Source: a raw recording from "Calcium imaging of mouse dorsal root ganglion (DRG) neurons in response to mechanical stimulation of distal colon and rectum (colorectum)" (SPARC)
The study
The authors image whole mouse dorsal root ganglia (DRGs) still attached to the colorectum ex vivo, and ask which sensory neurons respond to mechanical stimuli and to osmotic or inflammatory chemicals, and in which ganglia they lie.

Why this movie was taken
It is one of many recordings covering ganglia, animals and stimuli; nobody chose it for what it shows. L5 DRG, male mouse, 20.8 weeks, zymosan group. VGLUT2 neurons express GCaMP6f (brighter when calcium rises); widefield. The file name suggests graded colorectal distension (15 to 60 mmHg); onset times are not recorded. Only a small share of a ganglion's neurons serve the colon. Top: fluorescence, reduced in size. Bottom: same field, aligned, each spot's rise over baseline relative to its surroundings (black none, white 4%), lightly smoothed; field-wide changes are hidden, and movement, focus shifts or debris can light it up. Rings or crescents there are probably dust. 175 frames, 0 to 34.8 s, one in 12 of 2100 kept, so brief events can be missed. Scale not recorded.

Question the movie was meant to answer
Do any neurons in this ganglion change their calcium signal during the recording, and if so which, when and for how long?

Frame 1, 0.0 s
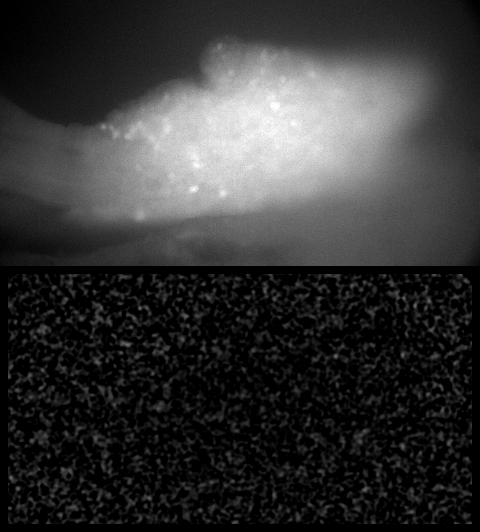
This L5 dorsal root ganglion houses the cell bodies of sensory neurons, each sending one axon branch to the periphery and another toward the spinal cord. The ganglion is the broad, glowing body, and it tapers at one end into a dimmer bundle, probably its nerve or root. Some axons end in the colorectal wall. In such afferents, stretch opens mechanically gated channels in the endings, and spikes travel to the ganglion and invade the cell body. Voltage-gated calcium channels then open, and the calcium entering brightens GCaMP6f. Distension, if applied here as the file name suggests, would test which cell bodies receive such spikes. From other work, mouse colorectal afferents lie mainly in thoracolumbar and lumbosacral ganglia, with relatively few in L5, so responders may be sparse. Zymosan in the colon is known to sensitise these afferents, although one recording cannot show that.

The ganglion now appears to be at rest. A few dozen cell bodies stand out, many clustered near the tapering end, above a haze from deeper, unfocused neurons. Their brightness could reflect more indicator, higher resting calcium or a shallow position, so it does not identify active cells. The rise-over-baseline map contains only fine noise, with no distinct cell-sized rise.

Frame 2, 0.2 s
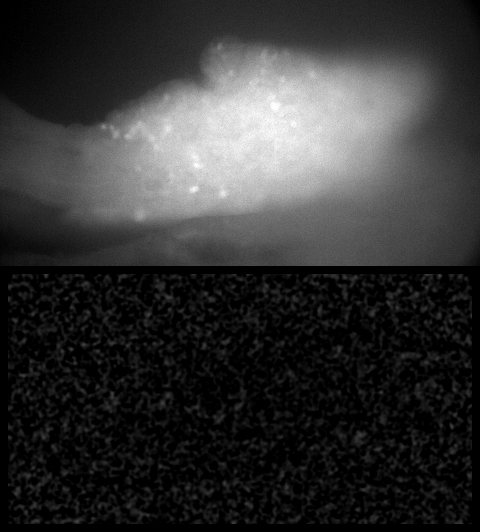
The ganglion's neurons show no detectable change in calcium over this fifth of a second. The same cell bodies stand out at the same brightness, including the cluster near the tapering end, and the rise-over-baseline map still holds only fine, shifting grain with no spot that persists at one cell body. The grain is slightly fainter than before, across tissue and empty background alike, so that is measurement noise rather than neurons quieting.

The interval is long enough to matter a little: in other neurons GCaMP6f brightens within roughly 50 to 100 ms of a spike burst and fades over several hundred milliseconds, so a strong burst reaching an in-focus cell body would probably have begun to show. Single spikes, or firing in deep, blurred neurons, could still go unseen. Silence fits afferents that are not being driven, but with no recorded onset it cannot tell whether distension has started.

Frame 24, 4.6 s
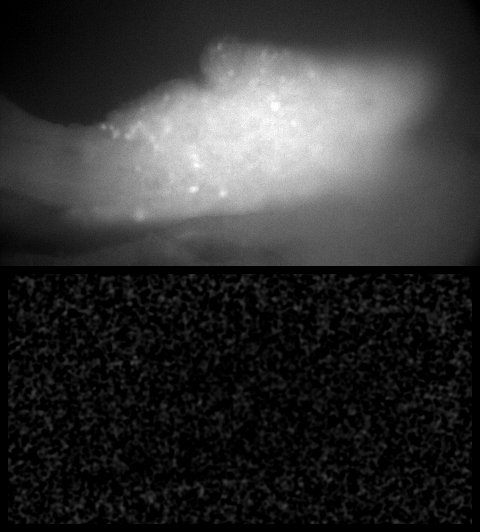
The ganglion's neurons stay quiet through these 4.4 s, and the tissue itself is still. The same cell bodies, including the cluster near the tapering end, keep their brightness. One soma in that cluster flickers faintly above the grain of the rise-over-baseline map at about 2.8 to 4.0 s, but its gain is only about 1%, no larger relative to its noise than chance peaks at other somata, so it does not count as a response.

This is stronger evidence than the first fifth of a second, because an afferent firing repeatedly for a second or more would build up calcium in its cell body, and GCaMP6f should hold that signal across several of the frames kept. So probably no in-focus neuron began sustained, vigorous firing here. Sensitised afferents can fire spontaneously in other preparations, but no neuron shows convincing bursts of that kind. Steady firing already under way could be hidden in the baseline, and sparse spikes or deep cells could still be missed. With no sign of mechanical disturbance, distension has probably not begun.

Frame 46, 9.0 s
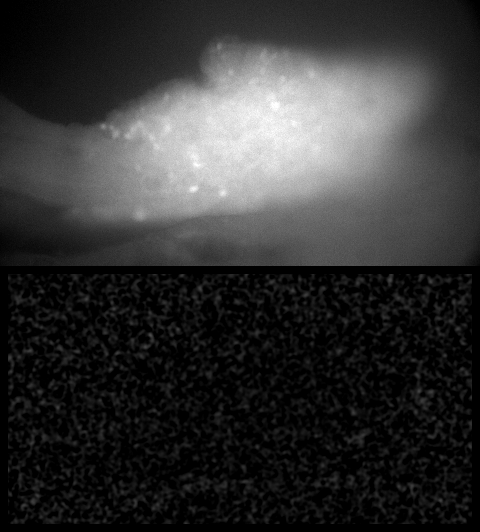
The tissue is probably under its first distension step, yet the in-focus neurons remain quiet to 9.0 s. At about 4.8 s all the somata shift together toward the tapering end, by less than a tenth of a cell width, and they stay displaced. A sudden onset and steady hold suit a pull passed along the nerve from the filling colorectum better than drift. The recording carries no pressure log. However, another distension recording of this ganglion shows similar held shifts, whereas a mucosal-flow recording shows one long shift, and published distension in a closely similar preparation used 5 s steps from 15 mmHg (PMC6513768).

Through this hold the same cell bodies, including those near the tapering end, keep their brightness. A low-threshold stretch afferent recruited strongly should have built up somatic calcium over several seconds, and no visible one did so detectably. Few responders are expected: in that study only 0.9% of colorectal afferents lay in L5, all high-threshold, so a first low step might drive none. Weak firing, or firing in deeper cells, could still go unseen.

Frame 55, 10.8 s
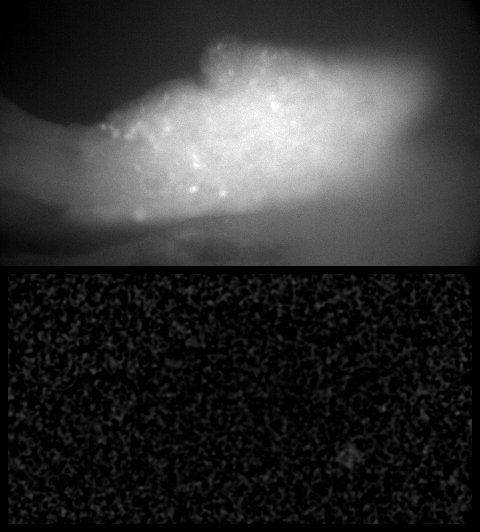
A neuron lying out of focus at the blurred lower margin of the broad end begins a calcium rise, while the in-focus somata, including the cluster near the tapering end, stay quiet. From about 9.4 s a faint patch climbs above the grain; it dims around 10.4 s and then recovers to 10.8 s, so more than one burst of spikes probably feeds it.

The patch is wider than the sharp cell bodies and no soma is distinct there, as scattered light from a defocused cell would look. Its identity as a neuron rests on another recording of the same ganglion at a different focus, where a compact, soma-sized spot brightens repeatedly at this same place. Debris or moving tissue is therefore much less likely.

The ganglion springs back toward rest at about 9.8 s, so the pull of the first probable distension step is released after some 5 s. The neuron's rise starts late in that step and continues after release, so it does not follow the stretch closely; spontaneous or delayed firing fits at least as well.

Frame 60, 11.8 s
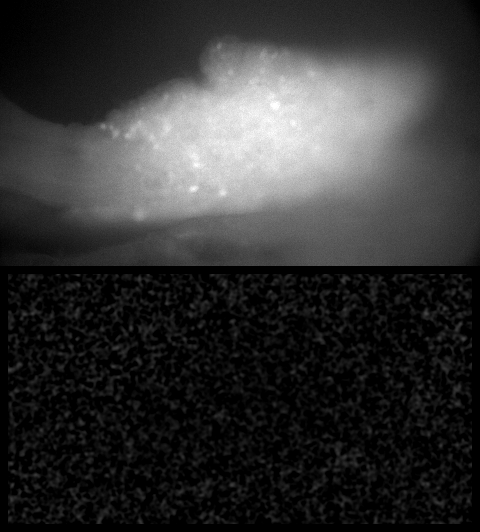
The defocused neuron at the lower margin of the broad end finishes its first excursion here, while the in-focus neurons, including those near the tapering end, remain without a calcium response. Its patch peaks at about 11.2 to 11.4 s, dims at 11.6 s and is barely above the grain at 11.8 s, still in nearly the same place, so the whole excursion lasted a little over 2 s.

Spikes probably slowed or stopped, letting pumps and buffers clear the calcium. Losing half the signal within about 0.4 s is compatible with that: the soma at this site falls as fast in the sharper recording of this ganglion, and in intact mouse ganglia GCaMP6f can resolve single spikes at up to 4 Hz (PMC6513768).

At about 11.3 s the somata begin to shift together toward the tapering end again, probably the start of a second distension step. The neuron's signal falls just as this pull begins, so stretch is not an obvious driver of this burst.

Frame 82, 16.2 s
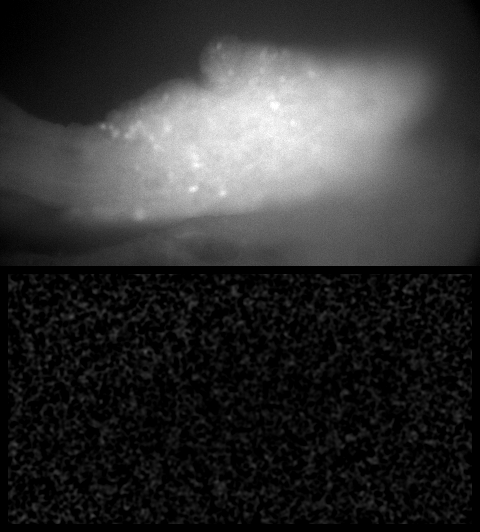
The defocused neuron at the lower margin of the broad end fires again during the second probable distension step, while no in-focus neuron, including those near the tapering end, shows a lasting calcium rise. A faint patch appears at 13.2 s, wavers, becomes clearest at about 14.2 s, when it is roughly 2 to 3% brighter than its surroundings, and is nearly lost by 14.8 s. Two or more short spike bursts, each admitting calcium that is then cleared, would give this shape.

The step itself shows in the tissue: the somata creep further toward the tapering end from 11.3 s, stay displaced, and spring part of the way back at about 16.2 s, again after some 5 s. The neuron's bout begins about 2 s into this hold and ends well before release. A slowly adapting stretch afferent would be expected to fire through most of the hold, so the timing fits irregular or spontaneous firing better, although a few spikes triggered by stretch cannot be excluded.

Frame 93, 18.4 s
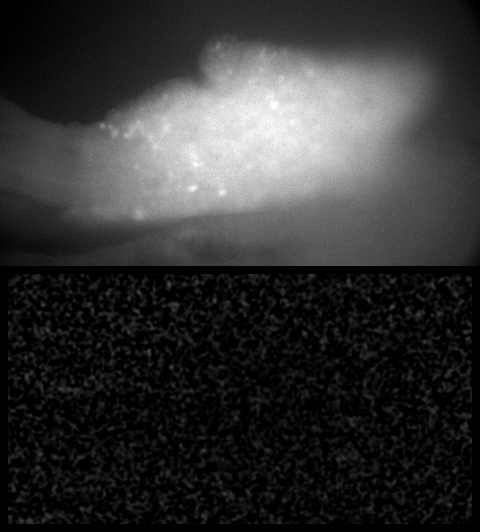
A third and stronger pull reaches the ganglion at about 17.8 s, yet no in-focus cell body shows a lasting calcium rise from 16.2 to 18.4 s. The somata rest close to their starting positions until then, when they jump together toward the tapering end by roughly a quarter of a cell width, more than in the two earlier pulls. Growing pulls that start about 6.5 s apart are what rising pressure steps in the attached colorectum should produce.

High-threshold afferents, the only colorectal class found in L5 in a closely similar preparation (PMC6513768), should begin to fire at such pressures, but none that is in focus does so detectably in the first half second. The defocused neuron at the lower margin of the broad end gives no clear rise either. Slight softening of a few somata comes with the displacement, so a small focus change explains it better than several neurons lowering their calcium together.

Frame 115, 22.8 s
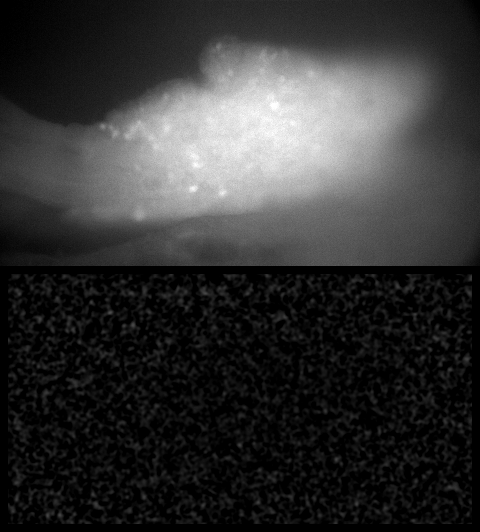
The defocused neuron at the lower margin of the broad end becomes active late in the third probable distension step, while the in-focus neurons in the cluster near the tapering end and in the upper lobe show no lasting calcium rise. Its site flickers weakly near 20.0 and 21.2 s, then rises clearly from 21.6 s to a peak near 22.0 to 22.2 s and is gone by 22.6 to 22.8 s. The weaker flickers are near the detection limit; the last is convincing.

This is the same place as its earlier bouts. Short bursts that come and go suit a neuron firing irregularly better than the maintained discharge of a slowly adapting stretch afferent. The clear burst starts about 4 s into the step, and no rise accompanies its onset.

The somata stay displaced toward the tapering end until about 22.7 s and then spring most of the way back, so the pull again lasted some 5 s. No in-focus neuron brightens during the hold or at release.

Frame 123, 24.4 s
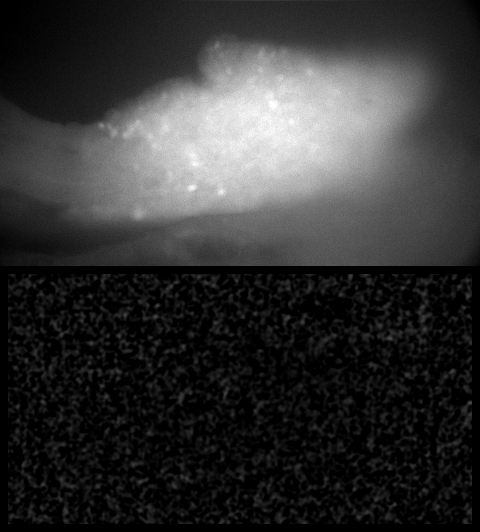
The strongest pull so far begins, but the ganglion's neurons stay quiet from 22.8 to 24.4 s. At 24.2 to 24.4 s the brightest cell bodies in the middle, along the lower edge and in the upper lobe are displaced together toward the tapering end, by less than half a cell width. None gains a lasting calcium rise, and the defocused neuron at the lower margin stays at baseline.

This is the fourth sudden pull. Starts about 6.5 s apart, with each shift larger than the last, match four rising pressure steps and suit neither bath flow nor slow drift. The colorectum, still joined by its nerve, is probably now near its highest distension, though no pressure record confirms it. A faint, diffuse brightening along the blurred upper edge of the broad end at 24.2 s appears with this movement and has no cell-like outline, so it is probably the moving edge rather than calcium entry.

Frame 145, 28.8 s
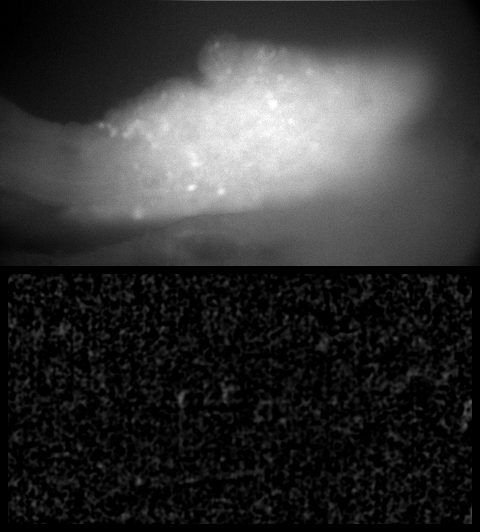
The ganglion is held under its strongest pull, probably the highest distension step, and no neuron shows a convincing calcium response. Two somata stand out weakly in the rise-over-baseline map through this hold: one on the lower edge near the tapering end, clearest around 25.8 and 28.0 s, and more faintly the bright one farther along that edge. Both look sharper rather than more active. Their peaks rise by roughly an eighth, but their images narrow and their total light hardly changes, while a bright soma in mid-ganglion blurs. That is what a slight tilt of the pulled ganglion would do; calcium entry should add light without sharpening the cell.

A faint line along the lower edge and mid-ganglion crescents, probably dust exposed by realigning the moving tissue, appear over the same period and fit this reading.

The defocused neuron at the lower margin stays at baseline through 28.8 s, although it fired during weaker pulls. If its visibility has not changed with the tilt, its firing does not grow with stretch.

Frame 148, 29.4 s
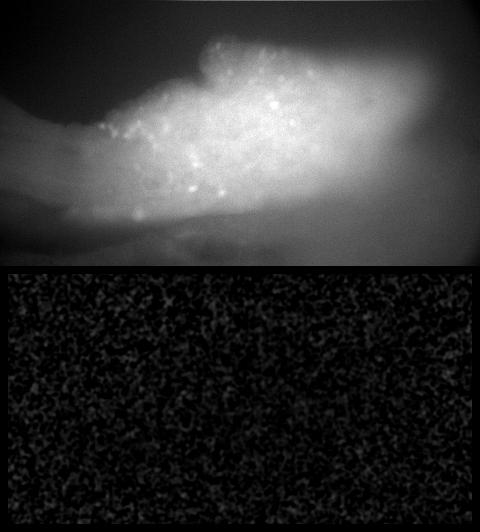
The strongest pull is released, and the weak signals on the lower-edge cell bodies disappear with it, so they were probably not calcium responses. At about 29.0 to 29.2 s the bright somata spring back together, away from the tapering end, and by 29.4 s have recovered over half of their displacement. The soma signal, the line along the ganglion's lower edge and the mid-ganglion crescents are all weaker or lost by 29.2 s and gone by 29.4 s. Calcium clearing from one neuron would not erase the edge and dust signals too, whereas a tissue shift would. Weak spiking beneath the artefact cannot be excluded.

The pull again lasted about 5 s, the fourth to do so, as expected when pressure in the colorectum is stepped up and let down. Spontaneous gut contraction would hardly keep such regular timing. No in-focus neuron brightens as the tissue returns; the site of the defocused neuron flickers near 29.1 s, but too weakly and too close to the movement to count.

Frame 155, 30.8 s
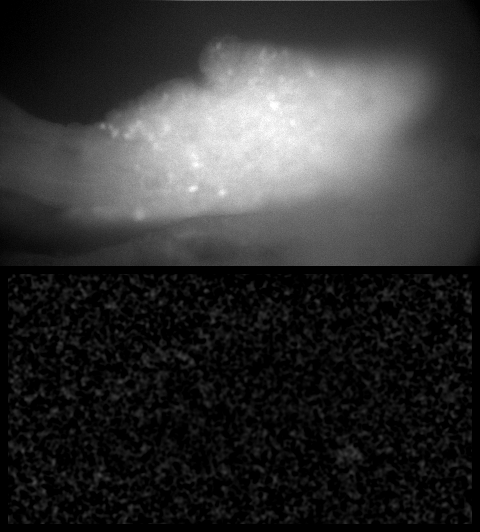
With the strongest pull over, the defocused neuron at the lower margin of the broad end fires again, while the in-focus neurons stay quiet. Nothing stands out there through 30.0 s; a faint patch appears at about 30.4 s, is clear by 30.6 s and persists at 30.8 s, at much the same place as before.

The bright somata are only creeping slowly back toward rest, so no abrupt pull accompanies this rise. Firing that was absent through the strongest pull and returns about a second after its release is not what a stretch-driven afferent should do. Irregular or spontaneous bursts fit better, although an off-response or recovery after strong stretch is possible.

A faint streak along the ganglion's upper edge, between the cluster near the tapering end and the upper lobe, strengthens over the same moments. It runs along the tissue border, not on one cell body, so slow settling of the ganglion probably explains it.

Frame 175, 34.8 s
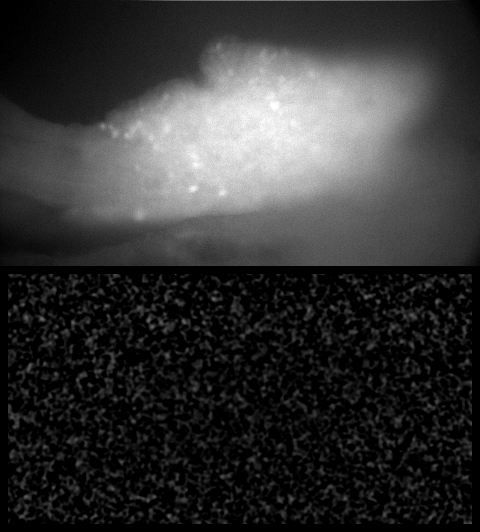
The recording ends with the in-focus neurons still quiet, and the defocused neuron at the lower margin of the broad end falls back to baseline. Its patch fades from 31.2 s, lingers faintly to about 31.8 s and is lost by 32.0 s, so this bout lasted about 1.5 s, and no further one follows. The streak along the upper edge fades over roughly the same period as the ganglion settles close to its starting position. The coarser grain at 34.8 s covers tissue and empty background alike, so it is noise, not widespread firing.

Over 34.8 s, the ganglion was tugged four times, about 5 s each and each time harder, probably by four distension steps in the colorectum. No in-focus cell body answered any of them convincingly. One out-of-focus neuron fired in several brief bouts that did not follow the steps and were absent during the strongest. Few L5 neurons serve the colon, so this is unsurprising; weak or deep firing remains possible.

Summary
This ganglion holds the cell bodies of sensory neurons, a few of which may serve the colorectum. In such afferents, stretch opens channels in the endings, spikes reach the soma, and calcium entry brightens GCaMP6f. The ganglion was pulled toward its tapering end four times, at about 4.8–9.7, 11.3–16.1, 17.8–22.7 and 24.3–29.1 s, each pull larger than the last and followed by a return. This matches four pressure steps of 5 s, as in a closely similar published preparation (PMC6513768). Another distension recording of this ganglion shows similar held shifts, with its first two steps starting 6.5 s apart as here, while a mucosal-flow recording shows one long shift, so distension is the probable cause. The in-focus somata stayed quiet throughout. One neuron, blurred at the lower margin of the broad end, rose weakly at about 9.4–11.8, 13.2–14.8, 21.6–22.4 and 30.3–31.8 s. Weak signals on lower-edge somata during the last pull were sharpening by movement.

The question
One neuron probably changed its calcium signal: the blurred one at the lower margin. In another recording of this ganglion at a different focus, a compact, soma-sized spot at the same place brightens repeatedly, including before any pull. Here its bouts lasted about 1–2.5 s, with clearest moments at 11.2–11.4, 14.2, 22.0–22.2 and 30.6–31.0 s. They began late in the first pull, within the second, late in the third and after the fourth, with none during the fourth, so they were not locked to distension. No in-focus soma gave a convincing response to any pull: rises of 3% would have been found in most, but rises of 1.5% or less often missed. During the fourth pull, two lower-edge somata became about an eighth brighter at their peaks but narrower, with nearly unchanged total light. Steady firing could sit in the baseline. Pressure was not logged, and only one focal plane is seen, so the quiet neurons cannot be called insensitive to distension.

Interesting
The ganglion's movement seems to record the stimulus. Regular, growing, held pulls point to pressure steps passed along the nerve rather than gut contraction or bath flow. I am confident of the timing and fairly confident of the cause. Logging colonic pressure with the images, and repeating the steps with the nerve slackened or cut, would test it.

The margin neuron's bouts ignore the steps. It may be spontaneously active, perhaps sensitised by zymosan, injured by dissection, or serving another target. That it is a neuron is fairly secure; why it fires is not. Retrograde tracing from the colon, imaging at its own depth, tetrodotoxin and vehicle-treated controls would help, although some nociceptors carry tetrodotoxin-resistant spikes.

The bright somata, many clustered near the tapering end, showed no convincing calcium change. They may express more GCaMP6f, lie shallower, or hold high resting calcium after dissection injury. A viability dye, a ratiometric calcium indicator and a final high-potassium challenge could separate these and show whether they can respond.

